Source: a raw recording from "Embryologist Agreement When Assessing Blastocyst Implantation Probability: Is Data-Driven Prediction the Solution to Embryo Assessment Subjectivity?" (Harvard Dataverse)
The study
Each recording follows one human IVF embryo in a microwell. The deposit's spreadsheets show that embryologists and a model graded the videos for implantation probability, and that three embryologists gave standard morphology scores. There are no treatment or control groups. This embryo's grades and outcome are not given in the caption.

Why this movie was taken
It is one recording of many, collected so that embryo assessments could be compared; it was not chosen for a particular event. One living embryo is filmed in a time-lapse incubator (EmbryoScope-type, inferred). Grey is label-free transmitted light at a single focal plane, so structures out of focus may be missed; the large ring is the well wall. There are 479 frames about 15 min apart (slightly uneven), from 0.1 to 119.7 h on the instrument's clock (frame 100 = 24.8 h, 200 = 49.8 h, 300 = 75.0 h, 400 = 100.0 h). Clock zero is inferred to be insemination. Pixel size, insemination method and culture conditions are unknown; no stimulus is recorded. The compressed video was shrunk to 360 px with fixed contrast, labels blanked and no registration; abrupt whole-field shifts in position, focus or brightness are probably instrumental.

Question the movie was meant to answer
How does this embryo's appearance change over about five days, when, and what could an assessor use to grade it?

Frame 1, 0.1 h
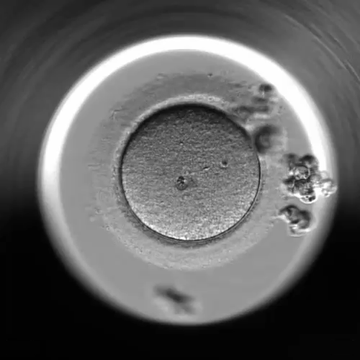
The system is a single human egg at the very start of development, when the question is whether it has been activated and will enter the embryonic programme. In a normal human egg, sperm entry triggers calcium oscillations that release meiosis II arrest. A second polar body is extruded, two pronuclei form, and maternal RNA and proteins then drive the first cleavages until the embryonic genome takes over, mainly around the four- to eight-cell stage. Compaction and a fluid-filled blastocyst normally follow by about day five. The recording tests how far, how evenly and how punctually this embryo does this, which is what an assessor would grade.

At 0.1 h the egg is one undivided, round cell with finely granular, fairly uniform cytoplasm, apart from a small refractile inclusion or vacuole near the centre and a smaller one nearby. No pronuclei are visible, as expected if clock zero is insemination. The broad translucent coat is the zona pellucida, probably with some residual matrix outside it, and the perivitelline space is very narrow. The clumped cells outside are probably leftover cumulus or corona cells. An egg already this bare at time zero suggests sperm injection, because in one sibling-oocyte study conventionally inseminated eggs entered time-lapse only after the next-day fertilisation check (PMC9037924); the method is not recorded here. A blurred round body beside the egg could be a polar body or another such cell; this focal plane cannot settle which, so neither meiotic stage nor fertilisation can be confirmed yet.

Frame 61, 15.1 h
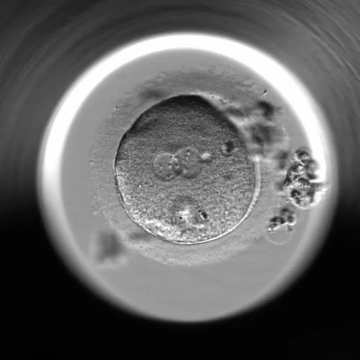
The egg has been activated and is now a zygote with two pronuclei. A refractile body comes into view over one edge of the egg at 0.9 h, stays there, and changes shape between about 6 and 9 h. It is probably a polar body. The focal plane shifts as it appears, so it may be the first polar body simply coming into focus; release of the second, and so the end of meiosis II, cannot be timed here.

No pronucleus is visible at 7.6 h. One small nucleus shows faintly from 9.1 h and a second by 11.1 h, and by 12.6 h the two lie side by side. They have enlarged by 15.1 h, with several nucleolar precursor bodies in each. In human zygotes, sperm-derived microtubules and dynein draw the pronuclei together while nuclear import swells them and DNA replicates. Two pronuclei of similar size fit normal fertilisation and clock zero as insemination, although their parental origin cannot be read here. A small clear vacuole also forms beside them by 12.6 h.

A dark inclusion is displaced toward the cortex between 5.1 and 6.1 h, probably by cytoplasmic flow, and the zygote becomes less round with flattened sides, suggesting cortical remodelling. A fine paired line crosses the zona at one place throughout, probably a narrow track such as a sperm-injection needle would leave.

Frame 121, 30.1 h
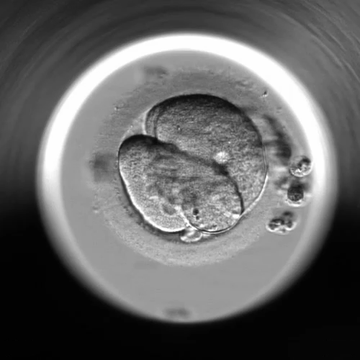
The zygote completes its first cell cycle and divides into two cells. From 17.6 h the nucleolar precursor bodies gather along the interface between the pronuclei, a polarisation that in human zygotes accompanies chromatin clustering near the centrosomes. One pronucleus is visibly larger by 22.6 h, and the small vacuole beside it enlarges. Both pronuclei are still outlined at 26.6 h and gone by 27.1 h; the cell then becomes rounder and draws back from the zona. This is envelope breakdown, with entry into mitosis and cortical stiffening probably driven by CDK1 and actomyosin.

By 28.9 h, about two hours later, cleavage has produced two smooth blastomeres, one of them carrying the vacuole. The sister then develops a notch from 29.1–29.4 h and still looks two-lobed at 30.1 h. Because it was first a single smooth cell, a transient cortical fold or partial furrow after cytokinesis is likelier than direct cleavage into three from a multipolar spindle, though overlap prevents ruling that out. A refractile body now lies outside the cells at that notch, strengthening the polar-body reading.

The two-cell stage comes about three hours after the injected-egg average of 25.9 h in one sibling-oocyte study, well within its spread (PMC9037924). An assessor would still watch whether the notch becomes a real division.

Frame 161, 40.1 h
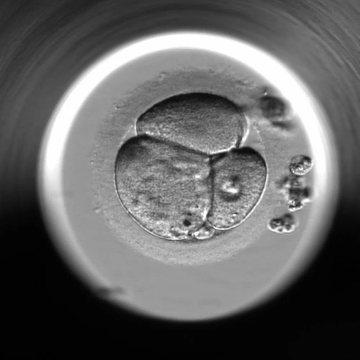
The embryo completes its second cell cycle and begins dividing asynchronously, reaching three cells. The notch is gone by about 30.9 h, leaving two blastomeres, so it was a transient fold or partial furrow that relaxed after cytokinesis, not a direct cleavage.

A nucleus re-forms in the vacuole-bearing cell by about 30.9 h, soon with scattered nucleolar precursor bodies, and at 35.1 h each cell shows one, which argues against multinucleation in this plane. DNA replication probably occurs during this interphase. The vacuole-bearing cell's nucleus vanishes between 38.1 and 38.4 h and its sister's between 38.9 and 39.1 h, consistent with envelope breakdown less than an hour apart. By 40.1 h the vacuole-bearing cell has split in two. One daughter inherits the vacuole, which persists as a round inclusion. The sister blastomere is still undivided but has lost its nucleus, so it is probably in mitosis.

About 11 h between cleavages is near the usual human pace. An assessor would next time the fourth cell's appearance.

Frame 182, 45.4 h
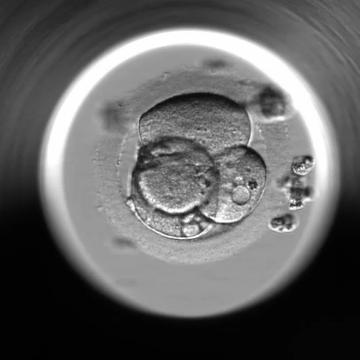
The embryo completes its second round of cleavage and probably reaches four cells, as the lagging large blastomere divides about an hour after its sister. That cell, smooth-edged at 40.1 h, is grooved by 40.6 h and has cleaved by 40.9–41.1 h, so it was already in mitosis at 40.1 h. By 41.4 h one rounded daughter overlies its neighbours and the other lies mostly beneath it, beside the zona. A spindle tilted relative to its sister's would explain this stacked, probably tetrahedral packing, in which overlap hides the lower cell's true size.

Small refractile bodies crowd the cleft during division, and a few persist beside the probable polar body and at the cell margin. They suggest cortical blebbing with minor fragmentation, some blebs perhaps being reabsorbed. The cell opposite spreads, then draws back by 43.6 h, probably displaced by its dividing neighbour.

Little changes afterwards, consistent with interphase, although no nucleus is clear. An assessor would note near-normal timing, a three-cell stage of only about an hour and low fragmentation.

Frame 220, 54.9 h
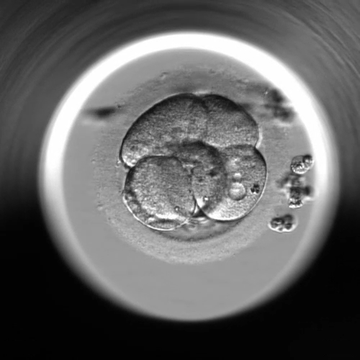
The embryo leaves interphase and begins its third round of cleavage, passing from four cells to at least five and probably six. Until about 51.6 h the blastomeres keep their arrangement. A nucleus with nucleolar precursor bodies is faintly visible in the large upper cell at 46.9 h and less clearly at 48.6–50.1 h, so that cell had re-formed a nucleus and was probably replicating DNA. By 53.4 h no nucleus shows and its margin is smoother, consistent with mitotic entry. A furrow cuts in at 53.6 h, and by 53.9 h a cleft separates two daughters that look unequal, though tilt could exaggerate this.

The stacked pair changes about an hour later. Its rounded upper cell is single at 54.6 h, but by 54.9 h a border runs through its place and a distinct cell lies beside the zona, next to a deeper, overlapping one. A second division fits this sudden step best, although overlap means displacement cannot be excluded. The vacuole-bearing cell remains undivided.

Refractile bodies in the lower cleft shrink from view by 53.4 h, through resorption or concealment. An assessor would note near-normal five-cell timing, roughly 13–14 h after the three-cell stage, and low visible fragmentation.

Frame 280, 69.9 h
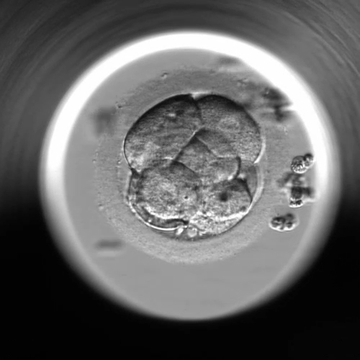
The embryo largely finishes its third round of cleavage by about 60 h, then enters a long interphase with probably seven to nine cells, though overlap prevents a firm count. By 57.4 h the vacuole-bearing cell has given way to smaller cells with refractile bodies between them, consistent with its division. A rounded cell overlying its neighbours moves centrally by 59.9 h as other clefts appear.

From 62.4 h rearrangement slows. Rounded interior contacts become straight, angular borders by 67.4–69.9 h, suggesting that adhesion, probably E-cadherin-based, is growing against cortical tension. Outer notches persist, so this is at most a prelude to compaction. Nuclei appear in an upper cell from about 64.9 h and probably in a lower cell by 69.9 h. In human embryos, major genome activation occurs around now, but it cannot be seen here.

Refractile bodies return beside the zona, favouring earlier concealment over resorption. An assessor would note acceptable timing, low-to-moderate fragmentation and uneven cells, with the two upper ones large.

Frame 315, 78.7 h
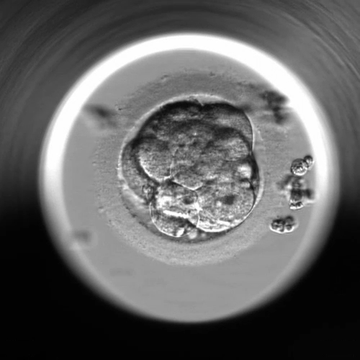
The embryo leaves its long interphase and begins a fourth round of cleavage, probably reaching ten or more cells. Little changes until 72.9 h, although the nucleus in one large upper cell fades, possibly marking mitotic entry. By 74.2 h the other upper cell has rounded and pulled away, opening a deep cleft spanned by a fine thread, perhaps a membrane strand. Mitotic cortical tension probably overcame adhesion here, so the straight borders at 69.9 h were reversible. By 74.9 h that rounded cell shows two overlapping outlines with refractile bodies between them, so it has probably divided.

The first upper cell follows: between 75.0 and 75.4 h it shrinks abruptly and a smaller rounded cell overlies the neighbour beneath it, suggesting its own division. New clefts at 77.2 h and smaller lower cells by 78.7 h suggest further, asynchronous cleavages, though overlap hides individual lineages.

At 78.7 h the upper surface is smoother and its cleft shallower, while space widens beside the lower cells. Renewed adhesion and actomyosin contraction may be starting compaction, but distinct lobes and borders show it is incomplete. An assessor would note renewed cleavage, persistent refractile fragments and the dark inclusion still visible in one lower cell.

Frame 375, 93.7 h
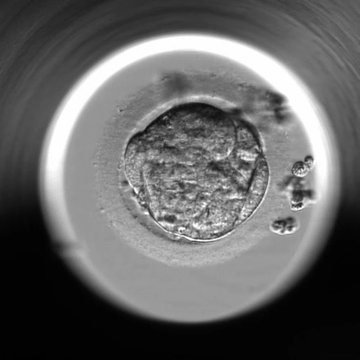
The embryo compacts into a morula, with transient relapses. By 81.2 h its outline smooths and borders fade, but at 82.6–83.1 h cells bulge out again along the lower flank, then sink back; at 83.7 h contacts converge near the centre, and by 85.1 h most cells form one rounded mass. This supports the compaction suspected at 78.7 h: E-cadherin adhesion and cortical actomyosin contraction probably flatten the cells together, while outer cells polarise.

A low lobe bulges from the opposite side at 86.2 h, and a larger, deeply notched one stands out at 87.4–87.6 h, is smaller by 89.6 h and leaves only a small bulge by 91.2 h. Mitotic rounding or local decompaction could explain this; permanent cell exclusion is less likely, since no large lobe stands apart at 93.7 h.

By 93.7 h elongated cells line two sides beneath the zona, and new borders outline the interior. These may be future trophectoderm, but no definite fluid cavity is visible. The dark inclusion persists within the mass, and small fragments remain outside it. An assessor would note timely, nearly complete compaction and next look for cavitation.

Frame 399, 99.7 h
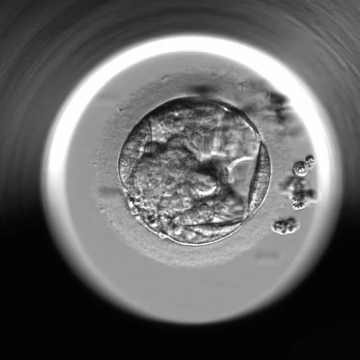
The embryo begins cavitating and becomes an early blastocyst. At 94.4–94.7 h it is still rearranging: the elongated outer cell rounds up and bulges away, then flattens back over the mass by about 95 h, so its contact was loosened only briefly. As it settles, a thin clear slit opens between it and the mass, already visible at 94.9–95.2 h and widening by 95.9 h. A second cell bulges outward between 96.2 and 96.9 h, and by 97.1 h the embryo nearly fills its zona. Smooth, translucent regions widen through 97.7–99.7 h, while granular cells gather on the opposite side and flattened cells line the zona.

Fluid accumulation fits this best: in mammalian embryos, outer cells seal with tight junctions while Na⁺/K⁺-ATPase drives ions, and water follows. Pressure probably stretches the future trophectoderm. The angular borders and bridging cell material suggest adhesions still resisting separation, or several spaces not yet merged.

The granular mass probably includes the future inner cell mass, but overlying trophectoderm prevents grading it. Fragments stay excluded beside the zona, with a dark inclusion now near them. An assessor would note timely cavitation, with no clear zona thinning yet.

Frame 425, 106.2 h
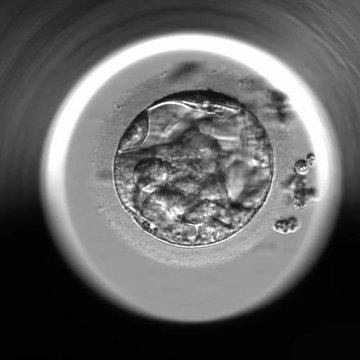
The early blastocyst keeps filling with fluid and now starts to expand, though not smoothly. Clear space, at first mainly beside the flattened outer cell, opens over the top of the granular mass from 101.9–102.9 h and is broad along two sides by 106.2 h. The embryo's diameter has grown by roughly 5%, with most of the gain after 103.9 h. Continued ion and water transport across a sealing trophectoderm would explain this, with separate spaces probably merging.

The flattened cell thickens by 102.9 h. By 103.9 h its place holds lobed cells with a notch in the outline, while the adjacent space narrows; the space reopens by 105.2 h. This suggests mitotic rounding and division within the epithelium, though a brief local contraction could look similar. Another outer cell domes into the cavity by 106.2 h.

The inner mass still shows large, rounded, loosely packed cells, so an inner cell mass cannot yet be graded. Fragments lie pressed against the zona, whose thinning is slight at most.

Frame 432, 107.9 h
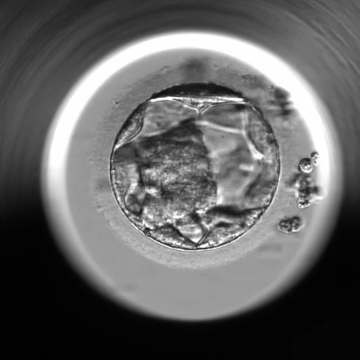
The early blastocyst is now expanding faster, its diameter growing by another 6% or so in under two hours, roughly a fifth more volume if it is near-spherical. Clear space widens steadily beside the granular mass, and by 107.2 h smaller spaces also open on its opposite flank and between it and the outer cells below. Continued ion-driven water influx, retained by an increasingly tight trophectoderm, would explain this.

The outer cell that domed into the cavity flattens, and its neighbours' borders straighten into fine lines meeting at angular junctions, as expected of an epithelium stretched by pressure. A Y-shaped strand still tethers the mass to the outer layer, probably a residual adhesion.

The granular mass consolidates: its rounded cells lose distinct outlines by 107.2 h and its cavity-facing edge smooths. Stronger adhesion among inner cells is likely, though a focus change could contribute. An assessor could now provisionally identify an inner cell mass, but overlying trophectoderm may contribute to it. Zona thinning remains slight.

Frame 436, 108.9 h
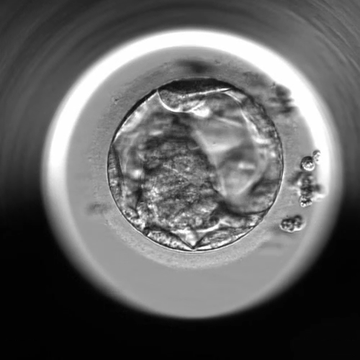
The blastocyst keeps expanding, its diameter gaining roughly another 4% in an hour, or about 11–12% in volume if near-spherical. Continued fluid influx through a sealed trophectoderm probably drives this, with no collapse that would point to a major leak.

The Y-shaped tether is no longer distinct by 108.2 h, as the outer cell it joined begins bulging inward. The mass's peak then withdraws and rounds off, so the strand probably detached or was resorbed, although it could have left this focal plane. That outer cell thickens through 108.7 h and by 108.9 h forms a sharply rounded lobe in the cavity. Mitotic rounding is plausible, but no chromosomes or furrow are visible, and local contraction after detachment could look similar. Its neighbour on the mass side instead flattens from a dome into a thin lining, as expected under stretch.

The granular mass stays cohesive, strengthening the provisional inner-cell-mass reading, though overlying trophectoderm still obscures it. An assessor would note sustained expansion with only modest zona thinning.

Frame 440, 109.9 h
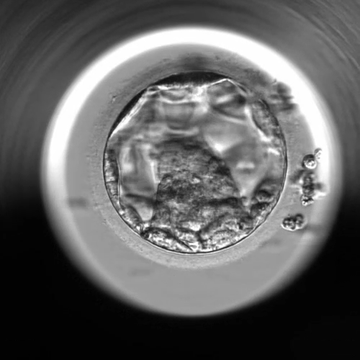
The blastocyst keeps expanding, gaining about another 5% in diameter, or roughly 15% in volume if near-spherical, as fluid continues to enter faster than it leaks. Fluid now opens the mass's previously crowded flank: a clear pocket appears there by 109.2 h and widens by 109.4 h, probably extending the main cavity as weak contacts between the mass and the wall give way.

The mass becomes a narrower, steep-sided mound anchored at its base, with a lower peak. Retained adhesion there and cohesion among its cells probably hold it together, strengthening the inner-cell-mass reading.

The outer cell that bulged at 108.9 h flattens steadily into a thin lining by 109.7 h, with no furrow seen. This makes mitotic rounding less likely than recoil or contraction after detachment, followed by stretch. At the mound's base, outer cells become lobed and their notch against the zona fills in, suggesting local rearrangement or division. An assessor would note a larger cavity and slight further zona thinning.

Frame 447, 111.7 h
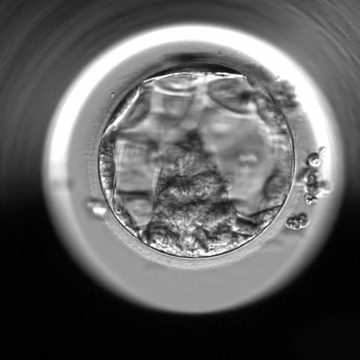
The blastocyst keeps expanding and begins to push material out through its zona. It gains roughly another 7% in diameter, or about a fifth or slightly more in volume if near-spherical, without a collapse, so fluid entry still outpaces leakage. The zona below the mass thins by about a quarter in under two hours, so pressure is probably stretching this coat as well as the trophectoderm.

At 111.4 h a rounded refractile body appears outside the zona exactly where the fine paired line has crossed it since the first day, and it is brighter by 111.7 h. That line darkens and sharpens between 109.9 and 110.9 h, just beforehand. Cytoplasm or trophectoderm being forced through a narrow pre-existing track, perhaps made by sperm injection, explains the match in place and time; the connection itself is not resolved.

The mass changes from a broad mound to a narrow cone: its shoulders retract, and by 111.7 h its apex tapers to a dark point, with a faint strand apparently running toward the outer wall. A remaining adhesion being drawn out could explain this, though overlying trophectoderm could mimic it. The lobed outer cells beside its base flatten by 110.4 h, which favours rearrangement and stretch over division. An assessor would note fuller expansion, a cohesive provisional inner cell mass and possible first herniation.

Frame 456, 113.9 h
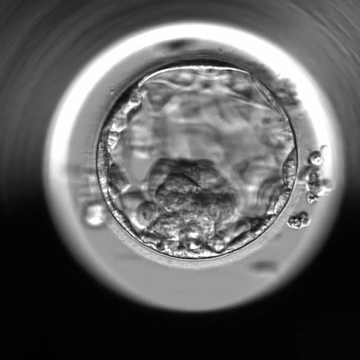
The blastocyst makes a small, brief contraction and then refills, while its inner mass rounds up. Its diameter creeps up until 112.4 h, drops about 5% by 112.7 h (perhaps an eighth of its volume), recovers by about 113.7 h and ends slightly above its start. Brief leakage through stretched junctions or at the zona breach, or an actomyosin contraction, followed by continued ion-driven water influx, would explain this.

The bodies outside the zona grow from one to a lobed cluster by 112.4–113.2 h. They began over an hour before the contraction, so their first appearance did not itself deflate the embryo.

The mass's cone shortens into a lobed dome during the same drop, then settles into a lower, flatter-topped mound. This supports a tensed adhesion at its apex giving way, with cohesion among inner cells rounding the mass, though the cause of the simultaneous shrinkage is unknown. A rounded cell now stands out beside its base.

Two neighbouring wall cells thicken inward by 113.2–113.7 h, then flatten into a lobed lining by 113.9 h; division is possible but no furrow is clear. An assessor would note rapid recovery, a compact provisional inner cell mass, an apparently more cellular trophectoderm and probable early herniation.

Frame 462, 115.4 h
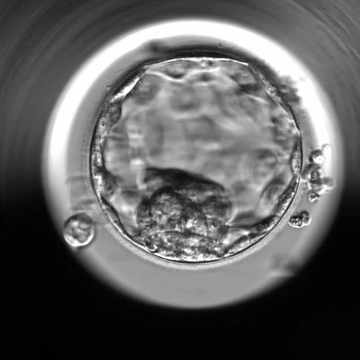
The blastocyst keeps expanding, gaining about 4–5% in diameter, or roughly 13–15% in volume if near-spherical. Continued fluid influx therefore outpaces leakage. At 114.2 h two neighbouring trophectoderm cells balloon sharply into the cavity, then round off by 114.4 h and flatten into thin lining by 115.2–115.4 h. Blebbing or brief cortical contraction fits this speed, although late mitotic blebbing is possible without a visible furrow.

The inner mass rounds into a compact, lobed ball, and the cell beside its base is no longer distinct, probably incorporated or hidden. A strand reaches the mass's top at 114.7 h; by 114.9 h a dark, pointed sheet spans it, perhaps a tethered cell layer stretched toward the wall.

Outside the zona, the rounded bodies first seen at 111.4 h are now larger and granular, and change shape and position from frame to frame. Bodies that appear at the zona track and bleb this actively fit herniating trophectoderm better than loose corona cells, whose clump on the other side stays still. An assessor should still check for continuity with the embryo.

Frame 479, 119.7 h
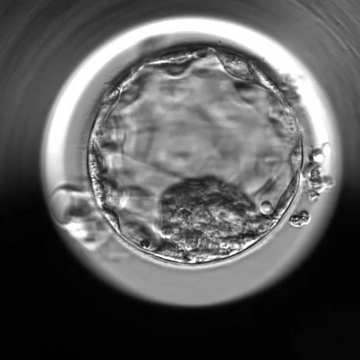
The blastocyst keeps expanding, but more slowly: its diameter gains only about 3%, mostly after 118 h. Fluid entry still slightly exceeds leakage, perhaps against rising zona resistance; the zona below the mass is now only about a third as thick as at 106 h.

The inner mass compacts. The dark sheet draws down over it by 116.9 h, rounded cell outlines fade by 117.7 h, and brief surface blebs smooth into a finely granular dome. This suggests stronger adhesion among inner cells. A small round vesicle persists beside it from 117.7 h, probably a shed bleb or fragment. Fine strands now span mass and wall, resembling the cytoplasmic strings seen in 79% of blastocysts in one time-lapse series (PMC9366165). Trophectoderm cells bulge and flatten in turn, without a clear furrow.

Outside the zona, the group at the old track multiplies and reshapes repeatedly, while the opposite clump barely changes. Blebbing trophectoderm herniating through that narrow breach remains the best explanation, though continuity is unproven.

An assessor would note an expanded day-five blastocyst, a compact inner cell mass, apparently many-celled trophectoderm and probable early hatching.

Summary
A human egg runs first on maternal stores, cleaves without growing, then builds a pumping epithelium around an inner mass. Two pronuclei formed by 11–12.6 h and vanished between 26.6 and 27.1 h. Cleavage gave two cells by 28.9 h, three by 40.1 h, probably four by about 41 h and at least five by 53.9 h. A long interphase with probably seven to nine cells followed, then asynchronous divisions from about 74 h.

Cells compacted between about 81 and 94 h, with brief relapses, probably through E-cadherin adhesion and actomyosin contraction. A first clear slit opened at about 95 h and widened into larger spaces from 97 h. Ion transport with water following, behind tight junctions, probably drove expansion: diameter rose about 40% between 99.7 and 119.7 h, nearly tripling volume if spherical. A small contraction at 112.7 h recovered within about an hour. The trophectoderm stretched, the zona thinned to about a third of its thickness at 106 h, and the inner mass consolidated from a loose mound into a compact dome. From 111.4 h rounded bodies emerged outside the zona, probably early herniation.

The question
The movie answers the descriptive question clearly and the grading question partly. Appearance changes from egg (0.1 h) through cleavage (45.4 h) and early cavitation (99.7 h) to expanding (109.9 h) and fully expanded blastocyst (119.7 h). An assessor could use two similar pronuclei, cleavage timing a few hours behind published injected-egg averages but within their spread (PMC9037924), low-to-moderate fragmentation, timely compaction and cavitation, rapid refilling, a compact inner cell mass and an apparently many-celled trophectoderm. Uneven cells count against it; the notch after first cleavage was transient and left two whole cells. I would favour a good morphology score. One focal plane leaves cell counts, trophectoderm quality and the hatching connection uncertain. Chromosome content and implantation cannot be read from these frames.

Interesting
The bodies outside the zona emerge at 111.4 h exactly where a fine paired line has crossed it since the first hours. Trophectoderm is probably herniating through a narrow pre-existing track, and an egg already stripped at 0.1 h makes sperm injection its likeliest source. Confidence is fairly high for the shared site and moderate for herniation and the track's origin. Focal stacks and membrane dye would test continuity, and laboratory records the insemination method.

Strands repeatedly link inner mass and wall, and the mass's cone shortened as the blastocyst contracted near 112.7 h. Tethers may carry tension, but the link could be coincidence, and leakage at the breach is another possible cause. Confidence is moderate for strands and low for mechanics. Actin imaging and laser cutting in donated or mouse embryos would test it.

A vacuole formed beside the pronuclei by 12.6 h; one two-cell blastomere carried it and only one daughter inherited it (45.4 h). A dark inclusion later lay near excluded fragments (99.7 h). The embryo may segregate damaged cytoplasm, but I could not follow the inclusion continuously. Confidence is low. Lineage tracing with organelle dyes could test whether such cells contribute less to the inner mass.

